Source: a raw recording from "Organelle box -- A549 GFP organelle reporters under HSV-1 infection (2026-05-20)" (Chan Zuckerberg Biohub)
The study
Live human A549 lung adenocarcinoma cells, each well carrying one GFP-tagged organelle marker, are left uninfected or given mCherry-tagged herpes simplex virus 1 (HSV-1) at MOI 3 and imaged on a spinning-disk confocal every 3 h.

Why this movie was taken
It is one of 14 infected fields (well C4) filmed with this marker; 9 uninfected fields (well D4) are the control. Nobody chose it for what it shows. Four panels of one field: top left, GFP-EEA1 (early endosomes), a maximum projection that may not span the cells' whole depth; top right, label-free phase, one plane; bottom left, viral mCherry, which fills infected cells, one plane; bottom right, Hoechst (DNA), one plane. Only 3 frames, at 0, 3 and 6 h after virus was added; later frames had no cells in focus and were cut. 0.349 µm per pixel. Fluorescence is shown with gamma 0.7 and fixed contrast; the brightest parts can saturate. No correction for bleaching, drift or focus. Cells can move, divide or detach unseen between frames. Fields of one well may overlap and are not independent replicates.

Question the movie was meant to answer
Do the early endosome marker, cell shape, nuclei and viral mCherry signal change over the first 6 h after virus is added, and if so, in which cells?

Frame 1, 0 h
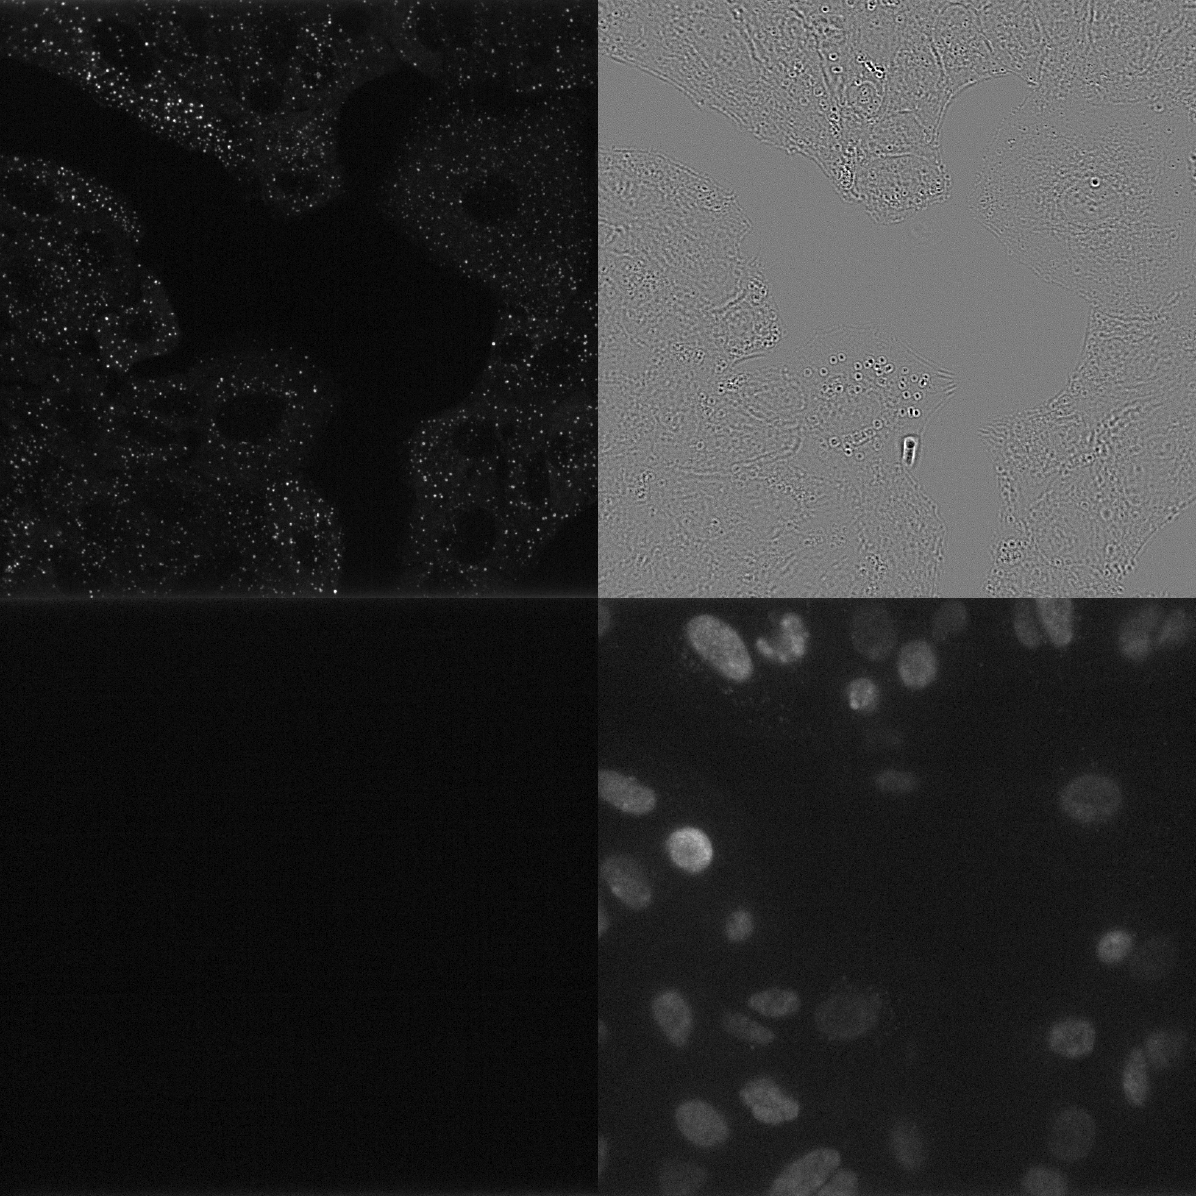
These A549 cells form flat epithelial islands around a cell-free gap, and their early endosomes are sorting what the cells take up. EEA1 is recruited from the cytosol by Rab5-GTP and the lipid PI3P, and it tethers incoming vesicles so they can fuse. GFP-EEA1 fits that cycle here: small separate puncta are scattered through the cytoplasm and absent from the dark nuclei, over a dim haze that is probably unbound protein. Cells differ already, with the densest, brightest puncta in a cell along the free edge of the upper island. The blurred nuclei show that focus is soft, so endosome size and brightness are probably underestimated.

The experiment asks whether HSV-1 disturbs this system. In other work the virus enters by fusing at the plasma membrane or after endocytosis, depending on cell line and receptor (PMC3192061); its capsids then travel to the nucleus, where viral genes are expressed. Viral mCherry is blank, as expected before expression, so it cannot show which cells have taken up virus.

Most nuclei are smooth interphase ovals, whose Hoechst brightness probably differs through DNA content, dye uptake or focal depth. One lobed nucleus and a small one with a bright clump, both in the upper island, cannot be effects of infection at this time; uninfected wells also contain lobed nuclei. A broad cell bordering the gap holds many round, refractile bodies, possibly lipid droplets or vacuoles, and keeps thin spikes at its margin. These are baseline variations.

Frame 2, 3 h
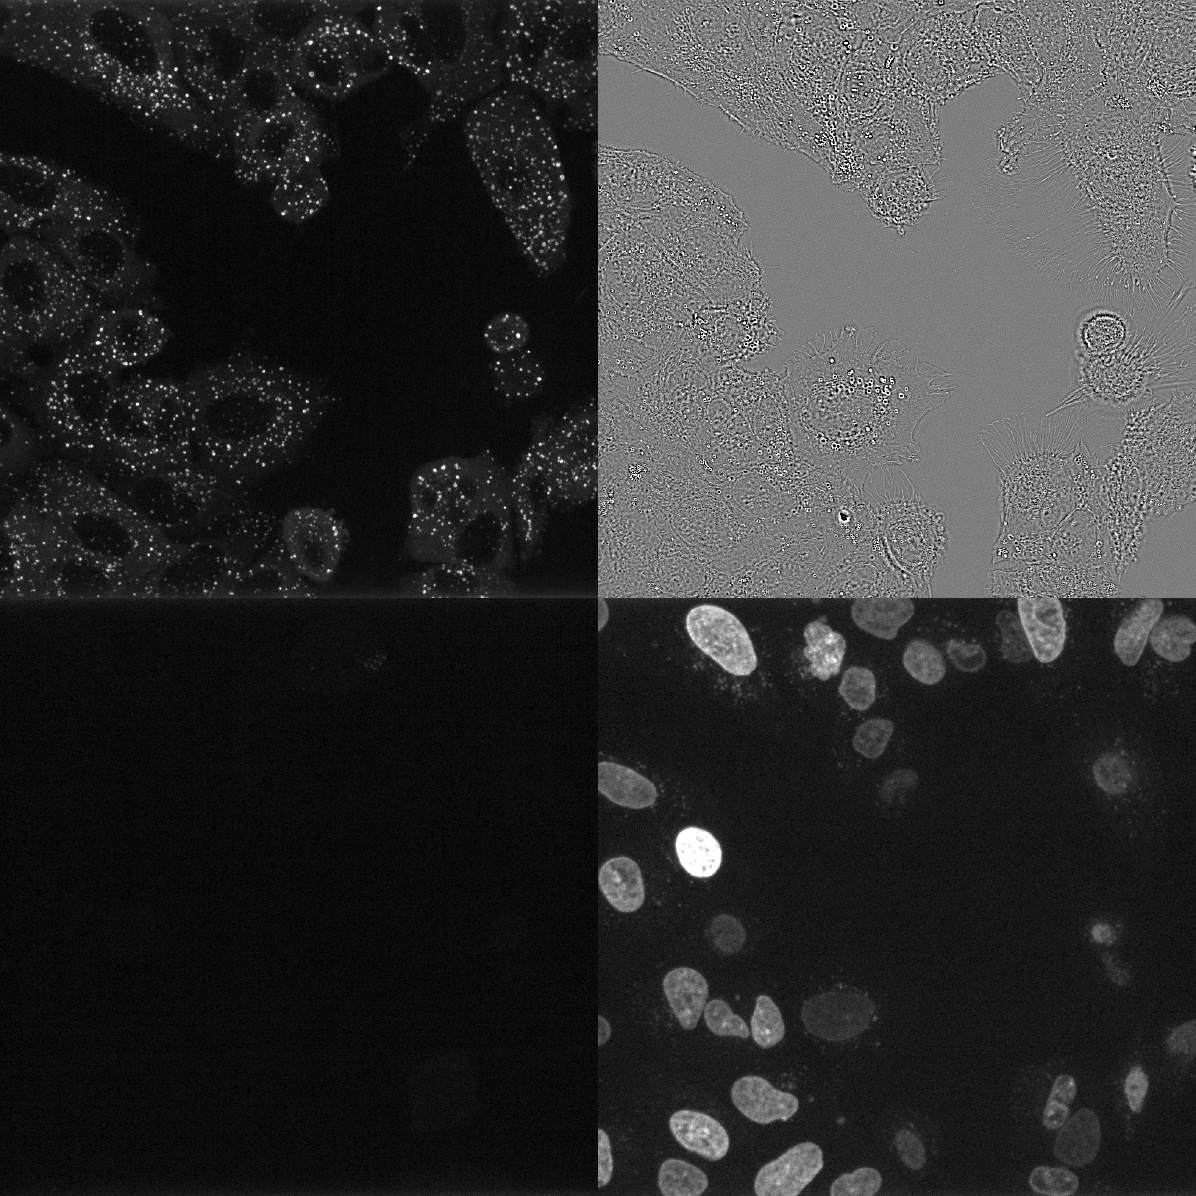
The cells on the far side of the gap have pulled in and lost much of their spread area. The broad cell there has contracted to less than half its former area, leaving long retraction fibres, and its nucleus looks smaller; two cells below it have rounded up. Two cells on the near side, at the tip of the upper island and the edge of the left one, are also drawing in, while the left island stays mostly flat. This fits weakened adhesion with actomyosin contraction. Uninfected fields gain a little cell cover over the same 3 h, so imaging light alone is an unlikely cause; virus and a difference between wells remain possible. The broad cell shows no clear mCherry, but the upper rounded cell is faintly above background.

Viral expression is starting in several cells. A lower-right cell and the one at the field edge below it carry a faint whole-cell mCherry signal, as does an upper-island cell or pair of cells, where bright specks lie over the Hoechst-dark interior of a nucleus. A lower-right nucleus also shows a Hoechst-dark pocket. These could be early viral replication compartments, which in Vero cells enlarge at around 4 h (PMC6832731), but focus at 0 h was too soft to exclude an earlier origin.

GFP-EEA1 puncta and haze are brighter almost everywhere, including in mCherry-blank cells. Endosomes may be fusing and enlarging, but nuclei are also much sharper, so better focus probably explains a good part; thicker cells would add to it.

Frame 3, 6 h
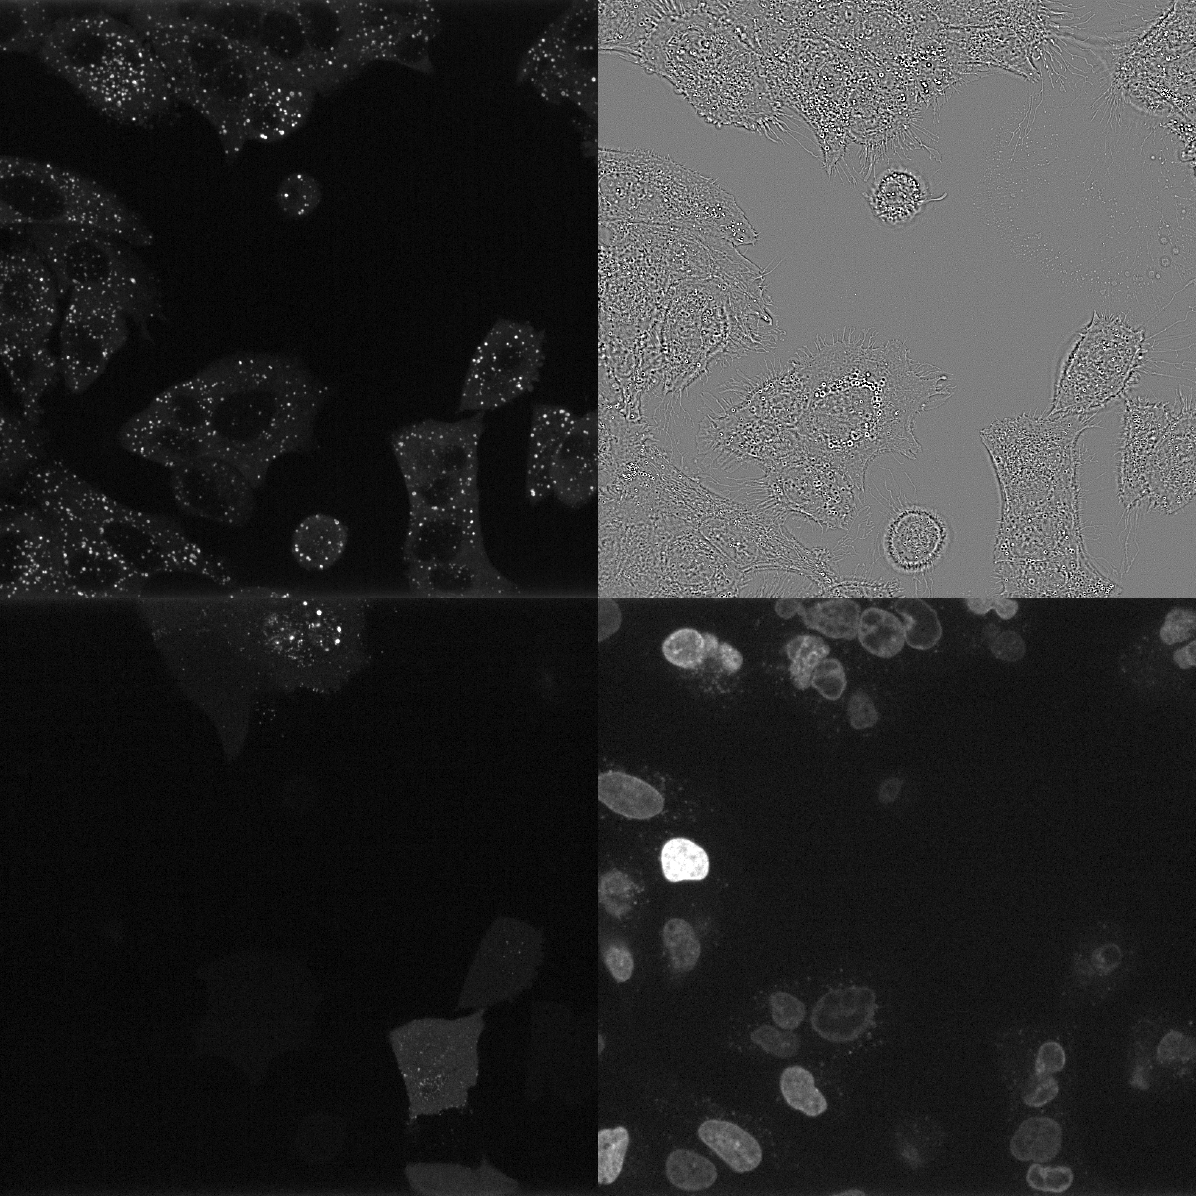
HSV-1 is now clearly expressing its genes, but not at the same pace in every cell; in other work onset varies between cells by more than 3 h (PMC5671993). The lower-right cell that was barely positive has become one of the strongest whole-cell mCherry signals, with the cell at the field edge below it close behind, while a narrow neighbour between them stays almost blank. A broad upper-island area is also positive, with bright foci over two of its nuclei. The droplet-rich cell and a far-right cell are faint, and most of the left island is blank.

Several nuclei in positive cells, including the droplet-rich one, now have a Hoechst rim around a darker interior. This fits viral replication compartments pushing host chromatin outward, though focal plane could contribute.

EEA1 does not change uniformly. The lower-right cell has less than half as many bright puncta per area as at 3 h but keeps its haze, perhaps because EEA1 left endosomes. The positive upper-island area also has few bright puncta; the large EEA1 clusters there sit in neighbours with little or no mCherry. A moderately positive cell keeps many, so any loss goes with the strongest expression.

The contracted broad cell has left its place, leaving adhesive remnants across its old footprint; it may have migrated or detached. The left island is splitting, and two edge cells are round, both faintly mCherry-positive. A spread, moderately mCherry-positive cell with a rimmed nucleus now occupies the earlier rounded pair's site, so that rounding was probably reversible in at least one.

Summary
Early endosomes in these A549 cells receive incoming vesicles, which EEA1 tethers using Rab5-GTP and PI3P. HSV-1 must deliver its genome to the nucleus before its genes are expressed, so mCherry reports expression rather than entry.

At 0 h, cells were spread, their EEA1 puncta were small in a softly focused frame, and mCherry was blank. By 3 h, cells across the gap had contracted onto retraction fibres or rounded, and EEA1 puncta looked larger and brighter almost everywhere, probably in good part from sharper focus. mCherry was faint in two lower-right cells, part of the upper island and one rounded cell, with specks over a hollow nucleus.

By 6 h, expression was clear but uneven. The lower-right cell had less than half its earlier density of bright EEA1 puncta; the positive upper-island area also had few, and the large EEA1 clusters lay in neighbours with little or no mCherry. Several nuclei in positive cells had a Hoechst rim, consistent with viral replication compartments. The left island was splitting and two edge cells were round. The contracted broad cell had left its place, fate unknown.

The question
This movie answers it partly. mCherry changes clearly: blank at 0 h, faint in a few cells at 3 h, then unequivocal at 6 h in lower-right cells and the upper island. Three uninfected fields stay blank, even in round cells, so the faint signals are probably viral.

Shape changes are also clear: cell cover falls from about 78% to 70% to 61%. It falls in two other infected fields and rises slightly in the three uninfected ones. Yet contraction at 3 h includes mCherry-blank cells, and only one well of each kind was compared, so infection is a likely cause, not a proven one.

Hollow nuclei go with mCherry: at 6 h, automated scoring of three infected fields finds 11 of 55 in mCherry-positive areas and none of 47 in negative ones; uninfected fields show about 1%. The first, at 3 h, was in a positive cell.

EEA1 brightening from 0 to 3 h is not specific to positive cells and is confounded by focus here; uninfected fields do not brighten. Fewer bright puncta at 6 h go with the strongest mCherry in this field and one other infected field, but not in a third. Other wells with matched focus are needed.

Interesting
1. The lower-right and upper-island cells that were faintly positive at 3 h held large EEA1 bodies, but so did several mCherry-blank cells, so large endosomes do not mark early infection here. They could still reflect heavy uptake, contraction or focus. Low confidence: few cells. Test: film every 10 minutes with labelled capsids, and inhibit Vps34.

2. At 6 h, strongly mCherry-positive cells have few bright puncta, while mCherry-poor upper-island neighbours keep large clusters. The almost blank cell below the lower-right one has only a few bright puncta, but has not lost density since 3 h. This argues against a field-wide focus artefact and for a cell-autonomous loss of EEA1 from endosomes. Moderate confidence in the contrast, low in the cause. Test: z-stacks with Rab5 and PI3P probes, scored against mCherry per cell.

3. The broad droplet-rich cell's refractile bodies, scattered at 0 h at a median of roughly 9 µm from the nuclear edge, gather to about 3 µm by 3 h and line the nucleus at 6 h, while its mCherry is only a trace. Microtubule-based transport or contraction could do this. Moderate confidence in the movement, low in a viral cause. Test: lipid-droplet dye, dynein inhibition and uninfected controls.

